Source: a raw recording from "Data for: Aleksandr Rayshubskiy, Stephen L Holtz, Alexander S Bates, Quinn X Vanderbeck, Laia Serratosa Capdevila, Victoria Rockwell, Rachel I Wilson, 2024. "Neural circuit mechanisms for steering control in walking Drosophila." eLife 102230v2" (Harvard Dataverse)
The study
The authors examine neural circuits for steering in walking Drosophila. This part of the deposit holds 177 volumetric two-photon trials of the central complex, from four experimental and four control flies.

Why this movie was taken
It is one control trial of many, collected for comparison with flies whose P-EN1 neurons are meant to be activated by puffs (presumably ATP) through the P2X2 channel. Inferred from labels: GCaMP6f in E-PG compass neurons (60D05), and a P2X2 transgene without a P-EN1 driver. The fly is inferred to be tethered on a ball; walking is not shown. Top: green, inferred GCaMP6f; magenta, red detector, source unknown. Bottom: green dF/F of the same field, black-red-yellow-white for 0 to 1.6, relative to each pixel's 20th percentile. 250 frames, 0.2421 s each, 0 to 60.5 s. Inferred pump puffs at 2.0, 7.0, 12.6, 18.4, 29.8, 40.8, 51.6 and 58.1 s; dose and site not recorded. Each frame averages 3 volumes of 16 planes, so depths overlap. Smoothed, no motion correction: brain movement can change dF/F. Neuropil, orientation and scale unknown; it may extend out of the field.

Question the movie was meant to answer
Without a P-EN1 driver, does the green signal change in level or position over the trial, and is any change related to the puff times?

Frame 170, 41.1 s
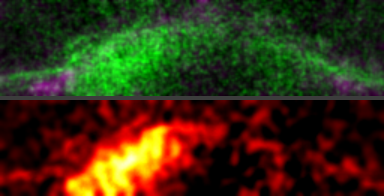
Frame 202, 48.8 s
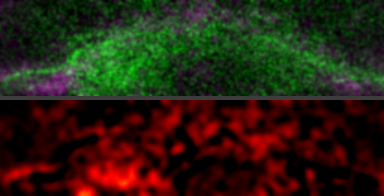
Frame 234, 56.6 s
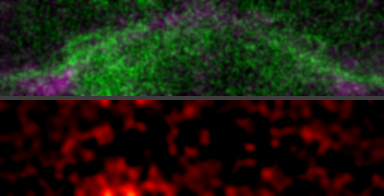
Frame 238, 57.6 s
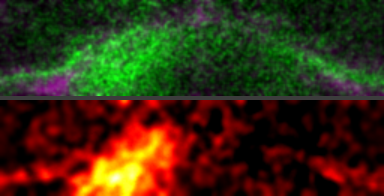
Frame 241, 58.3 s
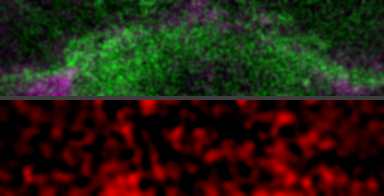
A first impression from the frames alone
Lateral processes are active on both sides when the bump is on one flank, and do not simply follow the local peak. Seen: the processes on both sides rise at 43.0, 46.7 and 57.6 s, when the peak is low on the original flank. The far process brightens although its adjacent flank is at baseline. The near process is strongest at 46.7 s, after about 4 s of sustained activity. It is much weaker at 25.8 s, when the flank peak is as strong or stronger but brief. Both processes are weak at 20.7 and 30.1 s, when the bump is on the crown and opposite flank. Known: neighbouring E-PG wedges project to opposite hemispheres, so one bump could drive gall-bound axons on both sides. That alone does not predict dependence on bump position or on how long the peak has lasted. Inference: axonal calcium may integrate a held heading, only some sectors may send axons through this plane, or the processes may belong to another cell type in 60D05.

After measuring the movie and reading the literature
Compass wires on both sides share one sector
In three recordings of one fly, thin nerve fibres leaving both sides of the brain's ring-shaped compass light up together when the compass activity sits on one flank, and they follow that flank almost at once rather than slowly adding it up.

E-PG neurons form the fly's compass: a bump of calcium moves round the ellipsoid body, and each neuron also sends an axon to the bridge and to a gall. The first reader saw thin processes on both sides brighten with the bump low on one flank, and wondered whether they integrate a held heading. Tracing, single planes and a cell-type marker, which a full answer needs, were not available.

The bilateral, position-dependent activity is real in fly02. In the main movie, at tabulated times with a strong left-flank bump the left process was raised in 12 of 12 and the right in 11 of 12; with a crown or right bump, neither was in 5 of 5. Over all qualifying frames the rise is 0.71 and 0.41 against at most 0.09 elsewhere. The two processes correlate at about 0.7 (null maximum 0.19). Two of two further trials of this fly agree. In-plane movement and red signal do not explain it, though red is a weak test of depth.

Slow integration is not supported. In 6 of 6 traces the best time constant is one frame or less, and simulated 1 s and 2 s integrators were recovered. The contrast between 25.8 and 46.7 s arises largely because 25.8 s is on the rise. Against this, residuals increase with held time in 4 of 6 traces, and the left process is relatively largest in the longest event; adding held time barely improves prediction (R2 change at most 0.013), so a small duration effect remains possible.

The best account is that each bundle seen contains gall-bound axons of a few neighbouring wedges. The connectome describes left and right populations offset by 22.5 degrees, and in 2 of 2 trials with the lower flank in view the right process is tuned lower than the left. Other flies do not repeat the left-flank pattern (0 of 2 measured): branches there follow other sectors, with one bilateral pair in fly17 chosen after seeing the map, and at most a marginal pair in fly22.

A single tuned lobe is not what the connectome predicts, four sectors per gall compartment. Averaging 16 planes may hide other axons, and labelling may be uneven. Cause and cell type remain inferred.

The source analyses only the ring. Gall calcium has been imaged in a dissected brain; I found no in vivo tuning of these axons, but key papers were closed. This is a modest, one-fly physiological match to known wiring.

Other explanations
1. Slow integration of a held heading (5% beyond about 0.5 s). Against: fit falls beyond 0.5 s in 6 of 6 traces; a 2 s term changes cross-validated R2 by -0.010 to +0.007, held time by -0.010 to +0.013. For: residuals rise with held time in 4 of 6 traces (L 0.38, 0.23, 0.40; R 0.40, -0.09, -0.13), and the left process/flank ratio is largest in the longest event. A supralinear left response explains part (R2 +0.015 to +0.038), but not the right (-0.006 to -0.027). A small duration effect is therefore not excluded.

2. Proportional to total arch signal: rejected in the main movie (r 0.27, 0.14); 0.55-0.60 in trials 8 and 11, so not excluded from those two alone.

3. Dimness of the right flank: its raw change is 20.6 against 59.5 units, so about a third of the response was expected; 0.05/0.04 dF/F was seen. Right-process gain for the right arch 0.01 [-0.14, 0.13] against 0.31 for the left. Rejected for the right process; less clear for the left in the main movie.

4. Movement in depth or scattered light (3%): red and in-plane tests are negative, but red is not tract-specific and is a weak depth test.

5. Another cell type in 60D05 with the same tuning (about 15%): not tested.

6. True functional silencing of other headings' axons (about 7%): not separable from anatomy here.

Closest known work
Nearest: PMC9477501 (opened by passages), connectome: all E-PG arborize in the gall, dorsal or ventral by wedge, four sectors at 90 deg per subcompartment, left and right populations offset by 22.5 deg. Same: neighbouring wedges feed both sides. Differs: anatomy only, and a comb rather than one lobe.
PMC5440168 (opened by passages): gall calcium imaged in a dissected brain during P-EN activation; gall arborizations called non-stereotyped. Differs: no in vivo heading tuning of these axons in the passages read.
PMC5306390 (opened by passages): E-PG flow to bridge and gall, model.
PMC6283239 (opened by passages): anatomy and names only.
PMC8356802: not in the open collection.
Left as new: in vivo, fast, sector-tuned activity in lateral processes on both sides of one fly. Seelig and Jayaraman 2015 and Wolff 2015 were not read, so absence in print is not established.

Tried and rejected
Slow integration beyond about 0.5 s; total-activity model (main movie); scatter from the adjacent flank for the right process; in-plane motion and red change; puff locking; dim-flank scaling for the right process. Trial 8 frames 1-25 were excluded because the field jumps about 31 px; the doubled tract in its SD image is that jump. A check failed on a library option. No held-out test of the fly17 pair was made.

Could projection or averaging have produced it? Frames average 3 volumes of 16 planes: this mixes depths, can hide axons of other sectors, and limits timing to about 0.24 s, so single-lobed tuning may partly be a sampling effect. Light above or below a process is only approximately removed by a neighbouring strip. Smoothing cannot link two processes at opposite edges of the field. Green values were rebuilt from 8-bit, gamma-coded frames that reach 255, so peak sizes and the supralinear term are approximate.

